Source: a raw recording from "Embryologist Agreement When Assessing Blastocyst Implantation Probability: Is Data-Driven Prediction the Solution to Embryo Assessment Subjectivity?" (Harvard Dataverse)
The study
Each recording follows one human IVF embryo in a microwell. The deposit's spreadsheets show that embryologists and a model graded the videos for implantation probability, and that three embryologists also gave morphology scores. There are no treatment or control groups. This embryo's grade and outcome are not given.

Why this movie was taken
It is one recording of the collection, made for embryo assessment and not chosen for any particular event. One living human embryo is filmed in label-free transmitted light (grey) at a single focal plane, so parts out of that plane are blurred or unseen. The large ring is the wall of the well. The incubator is EmbryoScope-type (inferred). 469 frames, about 15 min apart with slightly uneven spacing, run from 0.4 h to 117.6 h on the instrument's clock; clock zero is probably insemination (inferred). Frame 100 = 25.2 h, 200 = 50.2 h, 300 = 75.2 h, 400 = 100.3 h. No treatment is recorded; insemination method and culture conditions are unknown. Pixel size is not recorded. The movie comes from a compressed MP4, shrunk to 360 px, with printed labels blanked and no registration. Abrupt whole-field shifts of position, focus or brightness are probably from the instrument or dish handling.

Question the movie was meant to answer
How does this embryo's appearance change over the recording, and when do any changes occur?

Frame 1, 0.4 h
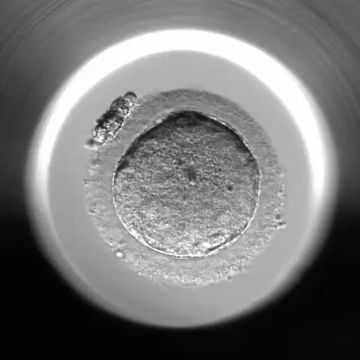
The system is a human egg at the very start of development, still one large cell inside the zona pellucida, the glycoprotein coat that binds sperm and later holds the cleaving cells together. A clump of small cells clinging to the outer zona is probably leftover cumulus or corona cells. So bare an egg this early would fit ICSI, although the method is not recorded.

In a fertilised egg, sperm PLCζ normally sets off calcium oscillations that release cortical granules and finish meiosis II. The second polar body is expelled, two pronuclei form and meet, and cleavage follows on stored maternal RNA and protein until the embryonic genome takes over at about the 4–8-cell stage. Compaction and a blastocyst would come around days 4–5. The recording asks how far and how punctually this embryo follows that course.

At 0.4 h the cell is undivided, with coarse granular cytoplasm and no visible pronuclei, as expected this soon after insemination if the clock starts there. It nearly fills the zona, leaving little perivitelline space, and I cannot identify a polar body in this plane. The short dark rod near the centre may be an inclusion or a surface fold. Fertilisation itself cannot yet be judged.

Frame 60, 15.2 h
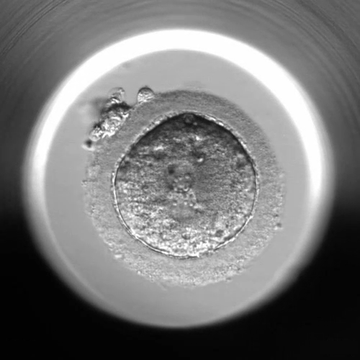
The egg has been activated and is now a zygote with two pronuclei, the usual sign of normal fertilisation. Its nearly uniform granular cytoplasm becomes patchier by about 6–8 h. A rounded nucleus holding a cluster of small bodies, probably nucleolar precursor bodies, appears near the centre by about 10.2 h, and by about 12.2 h a second one lies directly against it, with its own row of these bodies. From about 13 h to 15.2 h both outlines can be followed and the bodies sit mainly toward the shared boundary. The pronuclei are already apposed when both come into view, so their approach was either finished by then or happened out of this plane. In other human zygotes, microtubules from the sperm centrosome draw the pronuclei together and dynein carries organelles inward, which could explain this central meeting.

The cell has also drawn back slightly from the zona, a modest contraction common after activation. A small round body at its upper margin could be a polar body, but its extrusion was not resolved.

The attached cumulus-type cells changed shape and put out rounded blebs by 10.2 h, through motility or degeneration.

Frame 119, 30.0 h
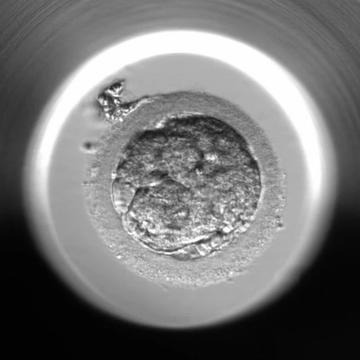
The zygote has completed its first mitosis, and the contacts inside the zona at 29–30 h outline three unequal compartments. The two pronuclei stay pressed together through 22.2 h, with their small nucleolar precursor bodies gathered near the shared boundary. At 22.4 h these bodies have gone and the pronuclei overlap as a lens-shaped zone; by 22.7 h both nuclei have vanished and the cytoplasm is finely uniform. CDK1–cyclin B normally drives this nuclear envelope breakdown so that a spindle can gather both parental genomes.

About two and a half hours later, at 25.2 h, the cell widens and pulls away from the zona at its poles. A furrow notches it at 25.7 h and two large lobes are separate by about 26.5 h. Cleavage is untidy: rounded blebs and fragments fill the cleft from about 25.9 h and surround the cells at 27.4 h. Unstable cortical actomyosin during cytokinesis could produce them. One lobe then resolves into an upper and a lower compartment between about 26.7 and 29 h, while the other stays large. A three-way first division, a large fragment, or an early second division of one cell could each explain this, and overlap prevents a choice. Fewer blebs stand out at 30.0 h, through reabsorption or moving out of plane, although clear pockets remain along the zona.

One attached cumulus-type cell flattened along the zona by 24.9 h, probably by spreading.

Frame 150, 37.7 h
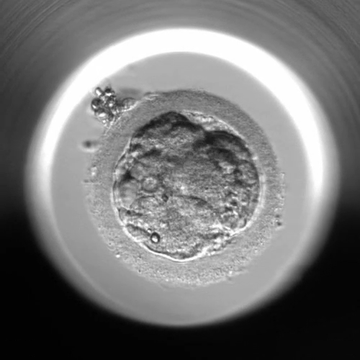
The embryo has probably entered its second round of mitosis. Until about 34.7 h the blastomeres keep the patchy cytoplasm of interphase, but by 35.2 h the largest is finely uniform, as the zygote was just before its first division. The clearing probably reflects mitotic reorganisation of organelles, although no spindle or nuclear breakdown is visible.

This cell stays large and smooth until 37.0 h. At 37.2 h a new notch opens in its free surface, away from its old contact with its neighbour, and by 37.5 h it is a deep dark cleft, as a cleavage furrow would be. By 37.7 h its outline is gone and small bodies crowd its former margin, so it has probably cleaved, again shedding fragments. That is roughly 11 h after first cleavage, a usual second-cycle length in human embryos.

Before this, at 35.2–37.0 h, boundaries separate this large cell from two smaller compartments, around a clear rounded body that may be a fragment or trapped fluid. This keeps an uneven or three-way first cleavage possible. Overlap prevents a final count.

The attached cumulus-type cells bead into rounded blebs, more consistent with degeneration than motility.

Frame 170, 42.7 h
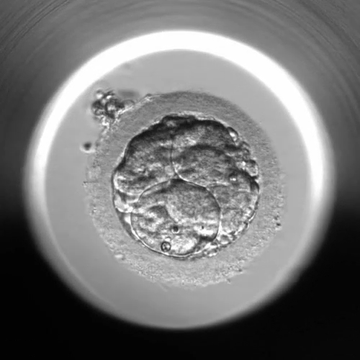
The embryo has completed much of its second cleavage round and is settling as a cluster of at least four blastomeres. Between 37.7 and 39.5 h the cells shift and their contacts are hard to trace, consistent with dividing cells rounding up and repositioning. By 41.0 h two upper cells meet at a sharp cusp above the lower cells, and this arrangement largely holds at 42.0 h, suggesting a return to interphase with contacts re-forming, probably through E-cadherin adhesion.

At 42.7 h contact lines separate two upper cells, one lateral cell and a large lower one. The sudden sharpness partly reflects a focus shift, so it does not date a division. A finely textured rounded area within the lower cell's outline may be an overlapping blastomere, so a fifth cell remains possible.

Small fragments still line the zona, so the debris of cleavage has not been fully reabsorbed. The broad boundaries remain distinct, with no sign of compaction.

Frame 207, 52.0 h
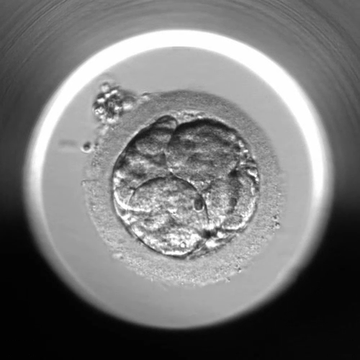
The embryo spends much of this interval in relative stasis, probably the interphase of its roughly four-cell stage, then reorganises in a burst that may open the third cleavage round. From 42.7 to 47.5 h the large lower blastomere keeps its outline, while the contact between the upper cells fades from view by 44.2 h, through overlap or tilting out of plane.

From 49.0 h new boundaries appear in the upper cells. At 50.5 h they cross as overlapping outlines, and by 52.0 h one large rounded cell bulges there, with a small lobe beside it and a dark crease through the lateral cell. Rounding by cortical actomyosin around mitosis could cause this, and the timing suits a third division, but I see no completed furrow, so simple repositioning remains possible.

A small dense body travels from the base of the lower cell to its contact with the lateral cell, probably a fragment carried by shifting cells. Contacts stay distinct, with no compaction.

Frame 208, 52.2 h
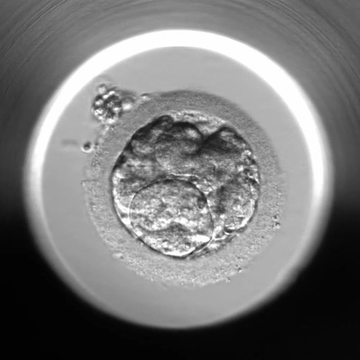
One upper blastomere is now dividing, which supports the earlier reading that its rounding at 52.0 h was mitotic and that the third cleavage round has opened. Within a single frame interval, about 15 min, its smooth zona-facing dome has folded into a deep notch between two lobes. This is probably a cleavage furrow drawn in by a contractile actomyosin ring, which RhoA positions midway between the separating chromosome sets in other animal cells. The notch fades before crossing the cell, so separation of the daughters is not yet shown. The furrow appears deepest on the free surface, though a tilted division plane could give the same view.

The lower blastomere keeps its place and the dense body at its margin, but its outline is now a nearly complete oval. It may be rounding as its neighbours shift, or its edge may simply lie closer to focus; it shows no furrow. The dark crease through the lateral cell has faded, so it gives no firm evidence of division there.

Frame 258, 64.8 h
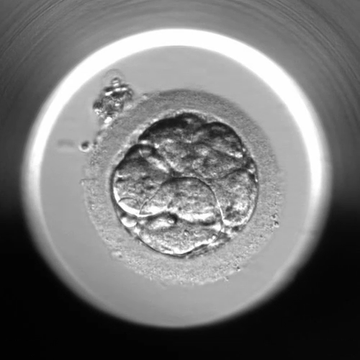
The embryo completes the division just begun, rests, then starts a new burst of remodelling, so it is probably working through its third cleavage round. At 52.5 h, one frame after the notch appeared, the dividing upper blastomere has become two rounded profiles separated by a cleft that runs to their inner ends, so cytokinesis was probably complete within about half an hour. By 54.2–56.5 h the daughters have flattened into shallow lobes, consistent with re-adhesion. The outer form then changes little until about 60.5 h, while contacts shift within.

By 62.8 h clefts deepen between the upper cells and a dark crease runs into the top of the lower blastomere. At 64.8 h the lateral cell opposite bulges behind a sharp notch, and the lower blastomere's oval outline has opened out toward that cell. A transverse band crosses the oval at 64.8 h, but a similar band lay across it from the start of this interval, while the oval was still whole, so it does not prove that this cell has divided. At least six compartments are distinguishable; eight cells are possible.

The dense body, or one like it, wanders within that oval and ends at the band, suggesting a fragment on or between cells. The cells remain individually rounded, so compaction has not begun. In other human embryos, major genome activation occurs around this stage.

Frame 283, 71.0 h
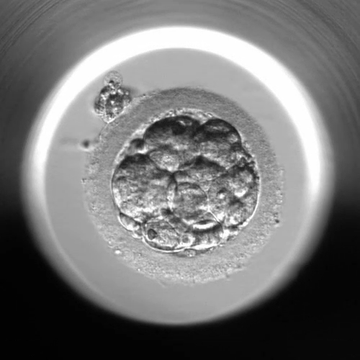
The embryo is probably finishing its third cleavage round with its cells out of step, making more, smaller compartments without adding volume. Between 65.3 and 66.6 h the former lower blastomere breaks up: a large, smooth, rounded cell emerges in the centre while a crowd of small round bodies fills the space beneath it, and by 67.0 h a smaller rounded profile stands in its place. Division of this cell with a burst of fragmentation is the likeliest reading, though sliding of overlapped cells could contribute. At 68.0 h a two-lobed outline appears between the central and basal compartments, but it flattens by 69.0 h, so I cannot call it a furrow.

By 69.0 h a cleft splits the basal region, and at 71.0 h it holds a small rounded compartment with a dense body inside or over it. This could be a small blastomere or a large fragment. The lateral cell, crossed by overlapping outlines at 65.8 h, becomes one large, smooth profile by 66.8 h and stays so, suggesting it lags its neighbours.

About eight or more compartments are likely, though overlap and fragments prevent a count. At 71.0 h a notch again separates the upper domes; contacts shift hourly, and cortical tension and adhesion have not yet smoothed the outline, so compaction has not begun.

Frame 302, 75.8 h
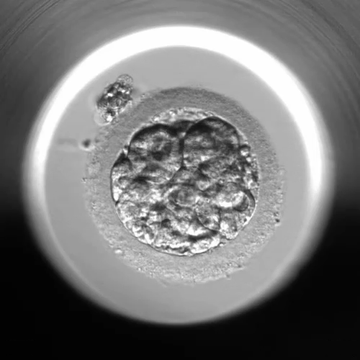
The embryo has begun another burst of divisions, probably moving into its fourth cleavage round with some third-round cells still catching up. The large lateral blastomere, smooth through 71.8 h, loses its outline at 72.5 h. By 73.5 h smaller rounded profiles occupy its place, and at 74.3 h a sharp notch separates two of them at the zona. It has very probably divided, which fits its earlier lag.

The lower half also breaks into many small compartments between 71.8 and 73.5 h, probably from several near-simultaneous divisions, though fragments and overlap prevent a count.

The upper cells behave differently. One rounds up by 72.5–73.5 h, then boundaries shift at 74.3–75.0 h until two large domes meet at a straight contact at 75.8 h, with another profile behind. Division or repositioning could explain this. Their size beside the small lower compartments shows strong asynchrony. The deep cleft between the domes argues against compaction so far.

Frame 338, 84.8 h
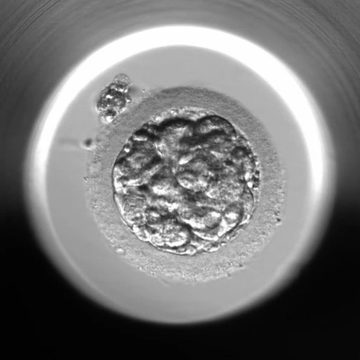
The embryo probably continues its fourth cleavage round, partitioning the large upper cells while contacts throughout the cluster keep rearranging. The paired domes of 75.8 h give way by 77.3 h to three smaller lobes, probably through division of one upper cell, though a neighbour rotating into view could contribute. A smaller cell then rounds up beside a broad dome at 80.3 h, so the upper cells are narrowing their size difference from the rest.

In the lower half, outlines overlap at 77.3–78.8 h and separate by 80.3 h. A round body lies within or over a lower cell from 80.3 to 83.3 h, then is lost from view by 84.8 h. It could be a nucleus, vacuole or fragment; its loss alone does not show mitosis.

The outer notches are shallower at 84.8 h, but smaller cells alone could explain this. Individual boundaries and internal clefts persist and fragments still line the zona, so adhesion and cortical tension have not yet produced clear compaction. A morula-range cell number is likely but uncountable.

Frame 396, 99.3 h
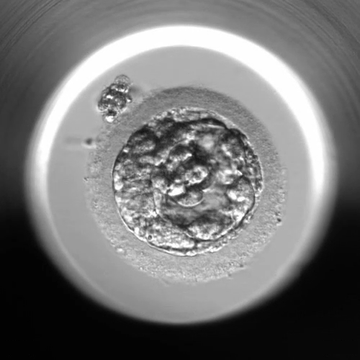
The embryo has compacted, but only in part, and by 99.3 h has probably begun to cavitate. At 87.3 h cell boundaries are still crisp. By 89.6 h many cells on one side merge into a mass with a smooth outer margin, as E-cadherin adhesion and cortical tension would produce. Separate lobes reappear above it at 92.1 h, so compaction is not steady, but by 94.6–96.8 h the mass is a broad, smooth-edged body. Several large cells opposite and below stay outside it, behind deep clefts, and fragments line the zona; whether these cells will join is unclear.

Between 96.8 and 99.3 h the change is fast. Smooth, clearer areas open within the mass around a central cluster of rounded cells, and the main cleft largely disappears. In other mammalian embryos, trophectoderm pumps sodium inward and water follows behind tight junctions, which would explain such a cavity. The central cluster could be early inner cell mass or cells lying over the cavity. A round, vacuole-like profile at 94.6 h is not traceable into it.

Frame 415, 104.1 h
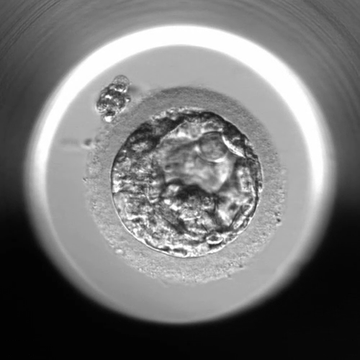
The embryo is now a blastocyst with one dominant cavity, which supports the earlier reading that cavitation had begun. Clear fluid surrounds the central cell cluster at 100.1–100.8 h. Between 100.8 and 101.1 h, within one frame interval, cells come to fill the former lower space, the fluid is left mainly above them and the embryo's outline draws in by about 1%. The cavity probably partly collapsed as fluid leaked past immature junctions, though embryo rotation could contribute. From 102.6 h the upper space clears and widens again, as continued trophectoderm pumping would produce.

The cluster now lies against the wall below the cavity and may contain inner cell mass, but overlapping wall cells and debris prevent a firm identification. Thin, lens-shaped cells line the upper wall, consistent with trophectoderm stretching under fluid pressure.

A broad granular region beside the cavity probably includes cells or fragments left out of compaction. A smooth round body at the cavity's edge by 104.1 h could be a bleb, vacuole or rounded cell. The zona shows no clear thinning, so expansion remains early.

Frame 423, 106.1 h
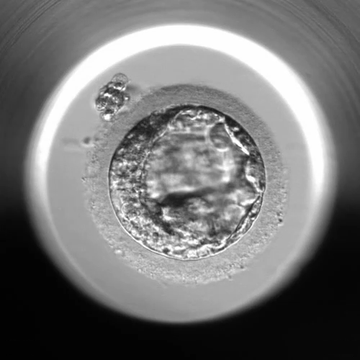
The blastocyst is refilling and expanding, with the cavity enlarging fairly steadily rather than in a sudden burst. Trophectoderm ion pumping and water entry, held in by maturing junctions, would account for this, and no collapse interrupts it. The cavity's border advances into the granular side while the cell cluster beneath is pushed down, its rounded top at 104.8 h becoming a lower, broader edge by 106.1 h. The cluster remains an inner cell mass candidate, but softer focus hides its cells.

The embryo's diameter grows by roughly 3–4%, while the outer zona edge barely moves, so the zona has probably begun to thin slightly.

A thin curved boundary now separates the cavity from the granular region, most clearly from 105.8 h. This may be stretched trophectoderm, with excluded cells or fragments trapped between it and the zona, although wall cells seen obliquely could look similar. The smooth round body persists but becomes a shallower dome against the wall, fitting an attached cell or bleb better than a free one.

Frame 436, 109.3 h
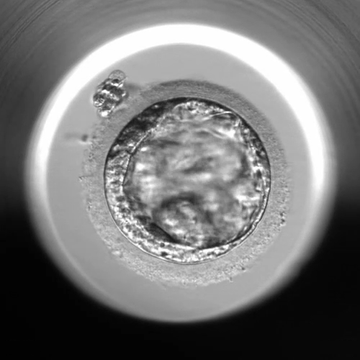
The blastocyst is now expanding in earnest, despite one small loss of fluid, and its coat is clearly yielding. It keeps growing until 106.8 h, then loses about 2% of its diameter within one frame interval at 107.1 h, as a brief leak or contraction would produce, and regains this within about an hour. Growth is then steady, reaching about 8% above the 106.1 h diameter by 109.3 h. The outer zona moves much less than the inner edge, so the zona is visibly thinner, supporting the earlier hint of thinning.

The cavity's thin boundary pushes into the granular side, squeezing it to roughly half its width. The pale clefts along the opposite wall close by 108.3 h, and the smooth dome there flattens into a lens. That fits an attached wall cell stretching under pressure, rather than a free body.

Below the cavity, the cluster gains a rounded outline by 108.8 h, strengthening it as an inner cell mass candidate. A dark strut linking it to the wall at 107.6 h gives way to a flattened wedge, probably a cell being stretched. Blurred cell edges prevent grading.

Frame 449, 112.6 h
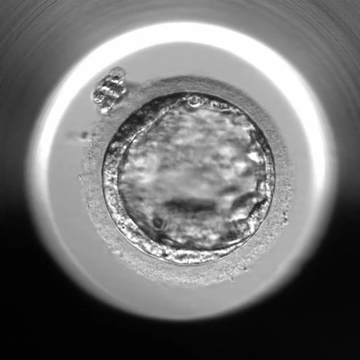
The blastocyst loses some of its fluid abruptly and refills within about one and a half hours. It grows about 5% in diameter to a peak at 110.8 h, drops about 6% in the next frame interval, roughly a sixth of its volume, and by 112.6 h has almost regained the peak. Fluid probably leaked through briefly opened trophectoderm junctions, perhaps helped by actomyosin contraction, and resealing plus continued ion pumping then refilled the cavity. The zona's inner edge moves in with the embryo, suggesting elastic recoil of the stretched coat.

Rounded wall cells already bulge into the lower cavity at 110.8 h, while the embryo is at its widest, so this first rounding is not a result of lost pressure. Cells rounding for division, or contracting, could have strained their junctions and helped start the leak, but nothing here shows that link. More wall cells round up at 111.1 h, where lost tension may add to it, and most flatten again as the cavity refills. The granular side thickens during the drop and ends thinner, more compressed by the growing cavity.

The rounded cluster at 109.3–110.3 h becomes a broad, low mass beneath a dark band. It remains an inner cell mass candidate, but its compact outline did not last, weakening that earlier support.

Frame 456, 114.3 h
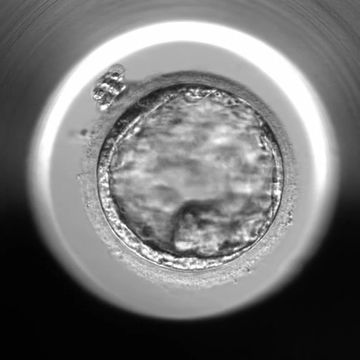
The blastocyst is expanding steadily without another collapse, growing about 8% in diameter, or roughly a quarter in volume if near-spherical. Trophectoderm ion pumping and water entry now appear to outpace leakage, which suggests that the junctions have resealed. The zona's outer edge moves much less than its inner edge, so the coat thins further, but I see no breach or hatching. The granular side is also squeezed thinner, and wall cells that still bulged into the cavity until about 113.1–113.6 h lie flatter by 114.3 h, as stretching would produce.

The cell cluster below the cavity changes from a low mass under a dark band into a rounded mound by 113.8 h, then a steep-sided one by 114.3 h, its free edge drawn away from the neighbouring wall. Adhesion and cortical tension probably gather its cells as the attached wall stretches, though rotation or focus could contribute. This restores support for it as inner cell mass, but its cells remain too blurred to grade.

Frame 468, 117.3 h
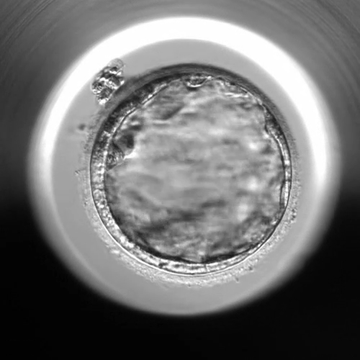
The blastocyst gives up a little fluid once more, then regrows to its largest size so far, so its epithelium still seals and pumps well after a leak. Its diameter falls about 4% between 114.6 and 114.8 h, regains the 114.3 h size by about 116 h, and ends about 8% above that. Brief junctional leakage or trophectoderm contraction probably caused the dip. The zona's outer edge moves much less than its inner edge, so the coat is now clearly thin, but I see no breach or hatching.

The wall beside the cluster thickens inward at 115.3 h, carries a dark, angular cell at 115.8 h, and is drawn thin by 117.3 h. A new angular group protrudes from the wall next to the granular side at 116.8–117.3 h, despite rising stretch, so dividing, detaching or dying cells are all possible.

The inner cell mass candidate sinks from a rounded dome at 114.8 h into a broad, blurred layer. Stretching, rotation or focus could explain this, so its compact shape is again unreliable evidence of identity.

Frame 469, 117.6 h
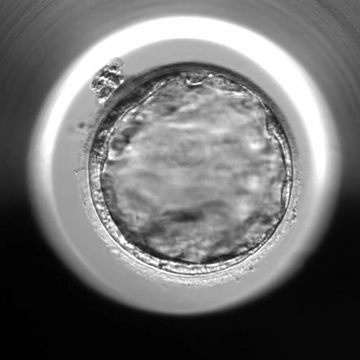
The blastocyst is still expanding as the recording ends. Its diameter grows about 1% in roughly 15 minutes, so fluid intake still outpaces leakage, and the thin zona shows no breach or hatching.

The angular group on the wall beside the granular side loses most of its protrusion. Its broad granular base flattens and the cavity boundary there moves outward, leaving a narrower cluster of small rounded profiles. Trophectoderm cells being drawn flat by rising wall tension would explain this quick change, though a focus or tilt change could contribute. It weakens the idea that the whole group was detaching, but the remaining profiles could still be dividing or dying cells. The lens-shaped cell on the upper wall persists, so stretching is uneven.

The inner cell mass candidate stays a broad, blurred layer. The embryo therefore finishes near day 5, if the clock starts at insemination, as an expanded, unhatched blastocyst, despite early fragmentation and incomplete compaction. Its implantation potential cannot be judged from this.

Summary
A fertilised human egg divides on maternal supplies inside its zona, then its cells adhere, form a sealed epithelium and pump fluid into a cavity. Here, two apposed pronuclei were visible from about 12–13 h and vanished between 22.4 and 22.7 h. The first furrow opened at about 25.7 h and two lobes were separate by about 26.5 h, with many fragments; three unequal compartments were outlined by 29 h. The second round ran from about 35 to 43 h, the third probably from 52 to 71 h, and a fourth, overlapping with late third-round divisions, from about 72 h. Until then, cleavage partitioned the egg without adding volume. Compaction began at about 88–89 h, wavered, and left several cells outside. Cavitation probably began at about 97–98 h, and one cavity dominated by 104.1 h. Trophectoderm pumping, presumably driven by ion transport, then outpaced leakage despite sudden partial collapses at about 107.1, 111.1 and 114.8 h, and probably a slight one at 101.1 h. By 117.6 h the embryo was an expanded, unhatched blastocyst, roughly 35–40% wider than the original egg, in a much thinner zona.

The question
The movie answers it partly: the major changes in appearance are clear, but several cell-level events are not. The 0.4 h frame shows one cell, 52.0 h distinct large blastomeres, 75.8 h many smaller uneven cells, 109.3 h a blastocyst with a thinning zona, and 117.6 h full expansion without hatching. Pronuclear loss is bracketed within one frame interval, first cleavage, compaction and cavitation within about an hour each, and each collapse within a frame or two. One third-round division, of an upper cell at 52.0–52.5 h, can be followed from rounding to two daughters. Cell counts beyond about four, completion of most other divisions and the number of cells at first cleavage remain uncertain, because cells overlap in one focal plane. Inner cell mass quality and implantation potential cannot be judged.

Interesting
First, cells or fragments left out at compaction (89.6–96.8 h) may persist as the granular region squeezed between trophectoderm and zona until 117.6 h. In other human embryos, cells that failed to join at compaction stayed outside the blastocyst, and most of those sampled had lost parts of their genome, some after three-way early divisions (PMC5575028). Whether the uneven first cleavage here did the same is a guess. I am moderately sure of the exclusion, not of its cause or function. Through-focus imaging with membrane labels, then sequencing excluded and included cells separately, would test it.

Second, the zona appears to lose material volume, perhaps about 40% if treated as a spherical shell, since its inner edge moves out far more than its outer edge. Compression that squeezes out water, or enzymatic erosion, could add to stretching. I am fairly sure of the thinning but less sure of the loss, because the outer edge is fuzzy and only one plane is seen. Calibrated three-dimensional measurements, inflation of isolated zonae and protease inhibition would separate these.

Third, the expanding blastocyst lost fluid abruptly three times, by about 2%, 6% and 4% in diameter, at intervals of roughly four hours, and refilled within about one to two hours each time. These are small: the usual clinical definition of collapse requires half the trophectoderm to leave the zona, and even then the mechanism is unknown (PMC10546075). Junctional leakage or contraction could be responsible; before the largest drop, wall cells were already rounding up. I am confident of the volume changes, not of their cause or of a regular rhythm. Fluorescent dextran entry and live actomyosin imaging would distinguish these.

